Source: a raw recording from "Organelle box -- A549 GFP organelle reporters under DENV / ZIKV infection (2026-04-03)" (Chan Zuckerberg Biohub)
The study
Live human A549 lung adenocarcinoma cells, each well carrying one GFP-tagged organelle marker, were imaged in 3D every 6 h on a spinning-disk confocal, uninfected or infected with dengue or Zika virus. With this marker there are 17 uninfected fields (wells A4, B4), 8 dengue fields (C4) and 9 Zika fields (D4). Fields of one well may overlap and are not independent replicates.

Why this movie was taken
It is one uninfected control field, well B4, for comparison with infected wells. Left panel: GFP-tagged RPL36, a marker for ribosomes, as a maximum projection that may not span the whole cell depth, at gamma 0.7 with fixed contrast; the brightest parts can saturate. Right panel: label-free phase of the same field, one plane. Scale 0.352 µm per pixel. There are only 4 frames, at 0, 6, 12 and 18 h after the first frame; in infected wells filming began a few hours after virus was added. Cells can move, divide or detach unseen between frames. Bleaching, drift and focus are not corrected. No channel reports infection, and the predicted nucleus and membrane channels are not shown.

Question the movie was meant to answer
How do RPL36 distribution and brightness, and cell shape and number, compare across 18 h without virus?

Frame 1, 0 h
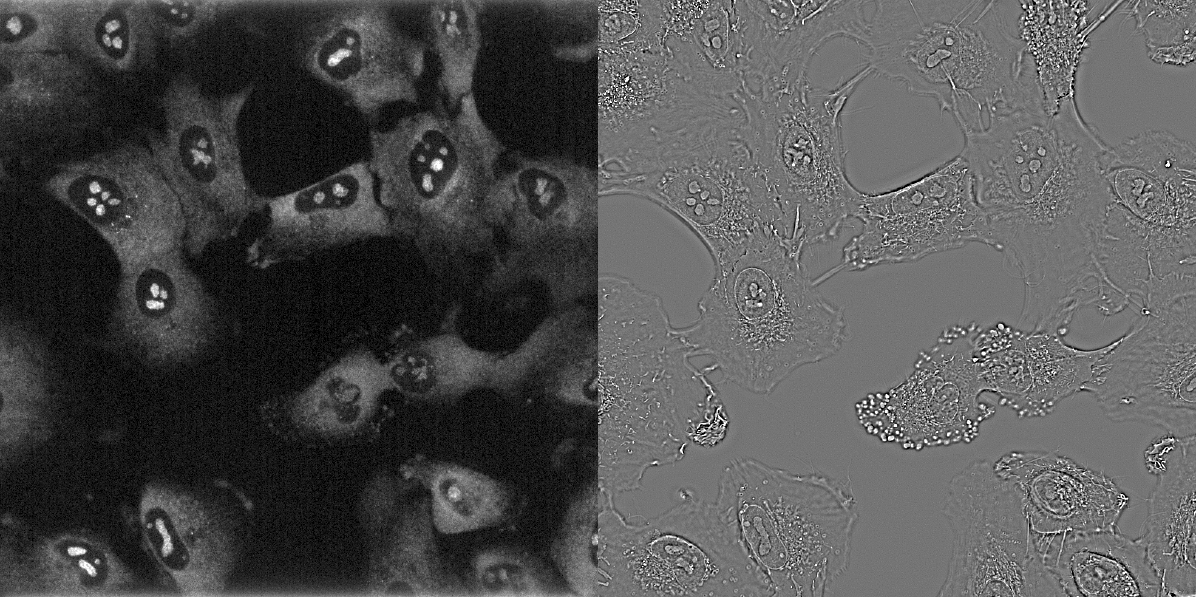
These uninfected A549 cells are building ribosomes and using them, and GFP-RPL36 marks both ends of that pathway. RPL36 is a large-subunit protein. From other work, it is made in the cytoplasm, imported into the nucleus and assembled with rRNA in nucleoli, then leaves in pre-60S particles that mature into translating ribosomes. The marker follows this route: it is concentrated in one to several nucleoli per nucleus, sparse in the surrounding nucleoplasm, and spread through the cytoplasm. The dark nucleoplasm fits particles passing through without building up, though a still image cannot measure flux, and free GFP-RPL36 would look the same as assembled ribosomes.

Dengue and Zika viruses depend on host ribosomes to translate their genomes, so this well sets how much marker distribution and cell number drift without virus.

The culture is subconfluent, with most cells flat, spread and touching neighbours around open gaps. Nucleoli vary in shape and brightness between cells, probably reflecting differences in expression, growth or cell-cycle stage. Two adjacent cells carry refractile beads along their margins and have dimmer, irregular nucleoli. They may be blebbing under stress or sisters respreading after division; with no virus present, infection cannot be the cause. No cell is clearly in mitosis.

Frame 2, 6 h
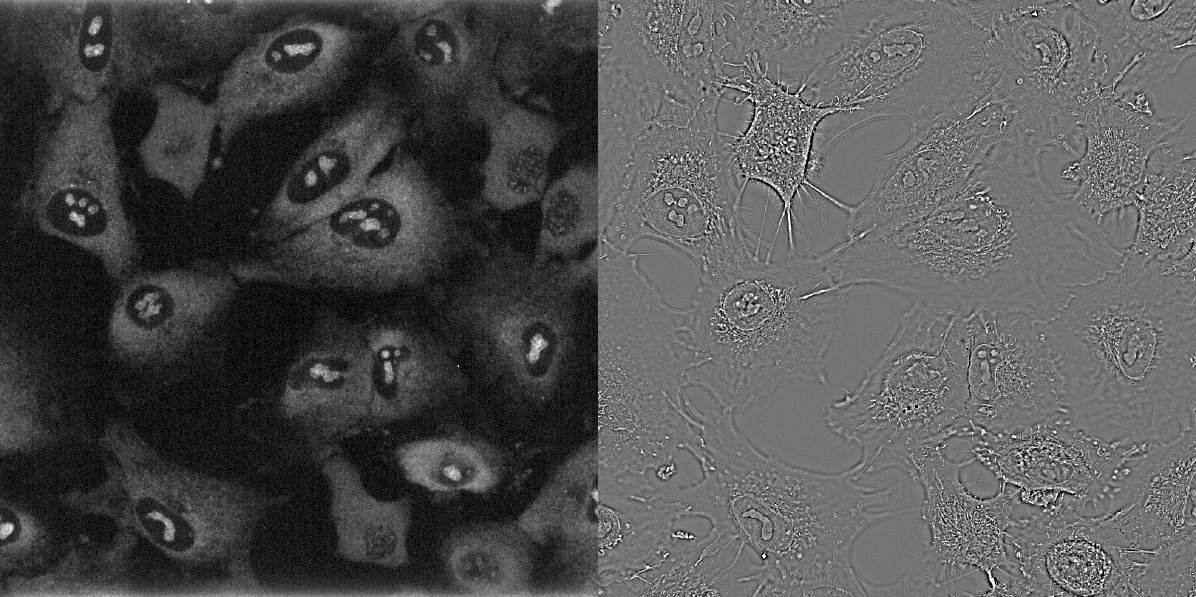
The cells have kept their ribosome-production layout while moving, spreading into gaps and dividing. Bare substrate shrinks from about a fifth of the field to roughly a twentieth, although nuclei still number about 20, so most of this closure comes from spreading. The beaded pair now appears as two flat, smooth-edged neighbours with compact, bright nucleoli. If they are the same cells, this favours sisters respreading after division over lasting stress, with RPL36 re-entering nucleoli as those rebuild.

One contracted cell trailing retraction fibres is in mitosis. It has no nucleoli and no nuclear outline; instead phase shows short rods, almost certainly condensed chromosomes, clustered where RPL36 dips in a ragged band about 12 by 7 µm. With the envelope open and nucleoli dissolved, RPL36 spreads through the cell and is only partly excluded from the chromosomes. In mammalian cells, rRNA synthesis stops and nucleolar proteins disperse by prometaphase (PMC3347620), and adhesions shrink to leave retraction fibres (PMC9106588); this cell stays fairly flat and angular rather than fully rounding.

A few small, granular cells, including two neighbours, have bounded nuclei filled with fine speckles instead of large nucleoli. Nucleoli reform from many small foci after division, so these are probably early-G1 sisters, though their divisions fell between frames.

Large, spread cells still have bright nucleoli in dark nucleoplasm, so nucleoli can be lost and rebuilt in some cells without virus.

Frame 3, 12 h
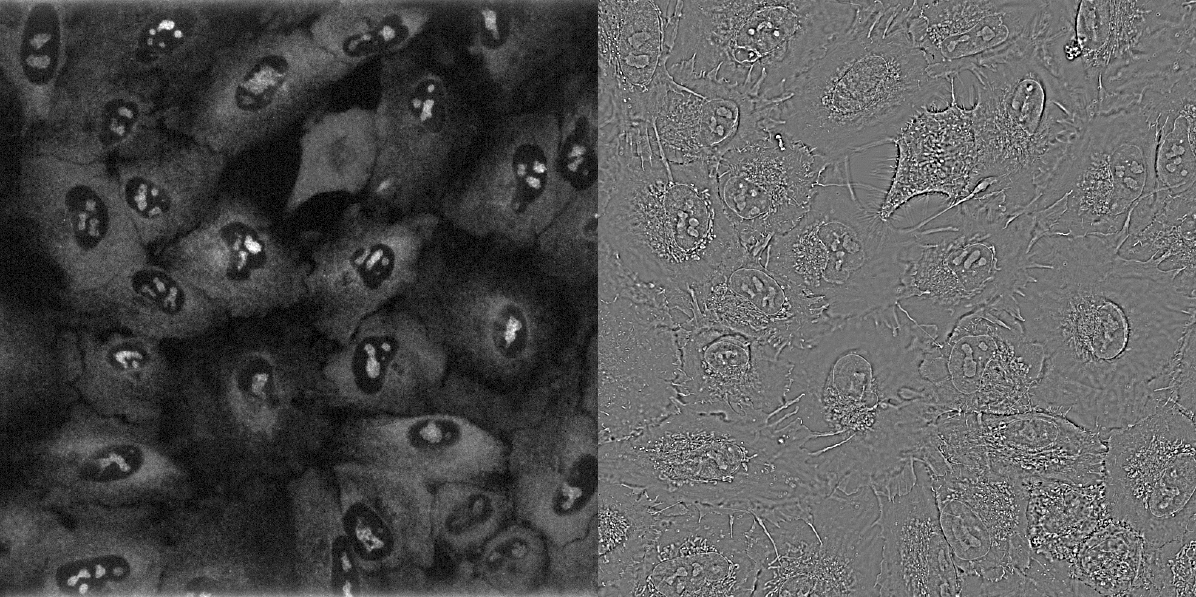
The culture is filling in: A549 cells have spread, migrated and divided into the open spaces, so nuclei in the field rise from about 20 to nearly 30 and almost no bare substrate remains. Immigration contributes an unknown share. One broad, thin cell with faint cytoplasmic RPL36 now occupies the former central gap.

Where the mitotic cell stood at 6 h there are now two neighbouring cells with fairly small nuclei and bright nucleoli. They are probably its daughters, which would mean it finished division and rebuilt its nucleoli within 6 h.

Another contracted cell, bordering a gap some 55 µm away among different neighbours, is in mitosis in its turn. Phase shows a rosette of rod-like chromosomes and no nuclear outline, and RPL36 fills the cell except for a dim, nucleolus-free patch about 12 by 10 µm, which fits prometaphase.

Nearly all other cells keep bright nucleoli in dark nucleoplasm, so ribosome assembly probably continues as the layer crowds. Where the two speckled neighbours lay, cells now have several bright nucleoli; if they are the same cells, this supports nucleolar rebuilding after mitosis. Lower down, two adjacent granular cells with dim, irregular nucleoli resemble the pair at 0 h and are probably new sisters.

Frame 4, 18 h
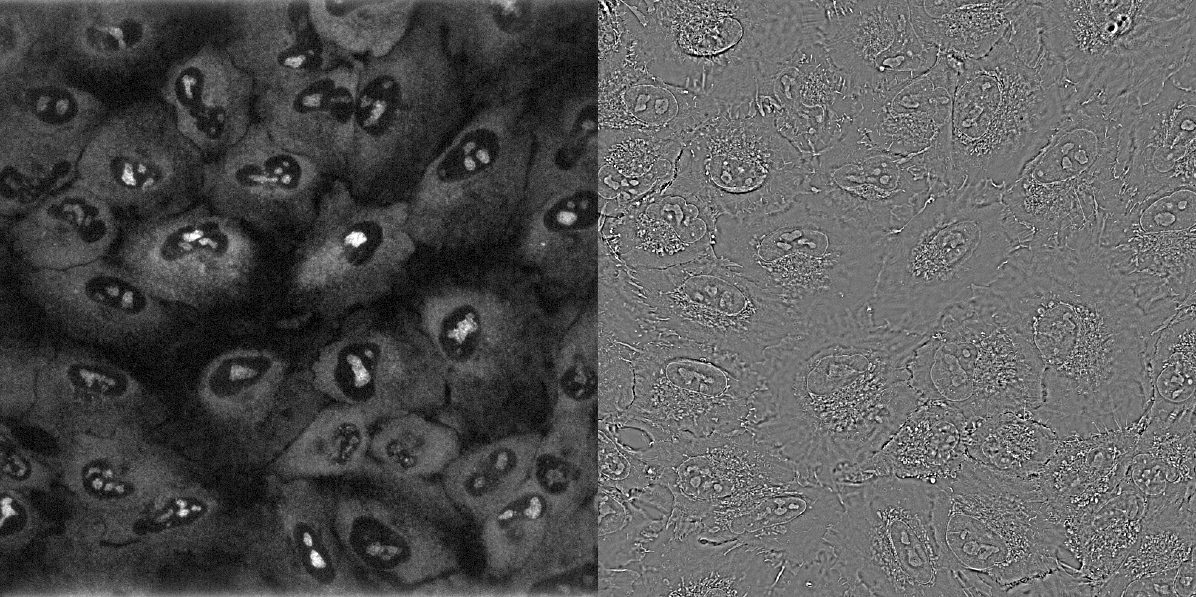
The uninfected culture closes its last large gap while keeping ribosome assembly organised. Nuclei rise from nearly 30 to about 35, probably through division plus some immigration, and compact nucleoli persist in dark nucleoplasm.

The cell in mitosis at 12 h is gone, and spread cells with clear nucleoli occupy its site. Two of them meet along a straight shared border and may be its daughters, but crowding and the 6 h gap prevent a secure match. Several cells there and elsewhere in the layer have lobed or closely paired nuclei. In at least one, phase shows the nuclear envelope itself bulging into lobes, so overlap in projection cannot explain it; others could be binucleate or overlapping. Lobing can follow faulty mitotic exit, but nothing here shows its origin, and with no virus present infection cannot be the cause.

A new pair of small, granular neighbours with speckled, dim nucleoli is probably early-G1 sisters. Near the similar 12 h pair, cells now have distinct nucleoli, consistent with postmitotic rebuilding.

One central cell's several nucleoli are replaced by a single bright one. If it is the same cell, they probably fused, as nucleoli can, though projection could overlap them. Without virus, then, nucleolar form varies between cells, but RPL36 shows no culture-wide redistribution.

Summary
A549 cells assemble ribosomal subunits in nucleoli and export them to the cytoplasm for translation. GFP-RPL36 marks both sites, though it reports abundance, not flux, and cannot separate free protein from ribosomes. At 0 h, spread cells around open gaps carried bright nucleoli in dark nucleoplasm and diffuse cytoplasmic marker; two neighbours had blebbed-looking margins and dim, irregular nucleoli. At 6 h, with about 20 nuclei still in view, a smooth-edged pair with compact nucleoli lay near their site. Other small cells had speckled nuclei, and one contracted cell was in mitosis, its nucleoli dissolved and RPL36 spread around a cluster of chromosomes. By 12 h there were nearly 30 nuclei and the large central gap had closed; two cells with rebuilt nucleoli lay where the mitotic cell had been, and a different cell was in mitosis. By 18 h about 35 nuclei formed a nearly continuous layer, several of them lobed, no mitotic cell was evident, and a new speckled pair had appeared. Division probably drove much of the increase and explains the paired cells, but migration also contributed.

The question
Partly answered. Without virus, RPL36 distribution was stable: most cells at 0, 6, 12 and 18 h kept bright nucleoli, dark nucleoplasm and diffuse cytoplasmic marker. A few cells departed from this in every frame, most strikingly those in or just out of mitosis. Nucleolar RPL36 was slightly dimmer at 18 h than at 0 h (medians about 15% lower), well inside the cell-to-cell spread, so no culture-wide brightening or loss is established; uncorrected bleaching and focus, saturation and the projection prevent a firmer comparison. Mean brightness of the whole field rose, mainly because cells covered more of it. Cells went from spread with open gaps at 0 h to closely packed at 18 h, and nuclei rose from about 20 to 35, mainly after 6 h. This single field cannot establish well-to-well variation or any difference from infected cells.

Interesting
1. Small, granular neighbours with dim, speckled nucleoli occurred at 6, 12 and 18 h. They are probably early-G1 sisters rebuilding nucleoli (moderate confidence), and could be mistaken for a viral effect in infected wells. Imaging every 5 min with a chromatin marker and a cell-cycle reporter would test this.

2. Contracted, angular cells with retraction fibres and near-uniform RPL36 appeared at 6 and 12 h. Both are in mitosis (high confidence): phase shows clustered rod-like chromosomes and no nuclear outline, and similar cells occur in other uninfected fields of both wells. These A549 cells divide without fully rounding, so a nucleolus-free, spiky cell in an infected well should not be scored as damage without checking for chromosomes. A chromatin marker imaged every few minutes would confirm the stage and the fate of the daughters.

3. Some spread cells at 12 and 18 h had brighter cytoplasmic RPL36 beside or around the nucleus, and phase granules also gathered near many nuclei. Ribosomes may be concentrated on perinuclear rough ER, but greater cell thickness there could give the same pattern (low confidence). An ER marker and a cytosolic volume marker, compared in the full 3D stack, would test this.

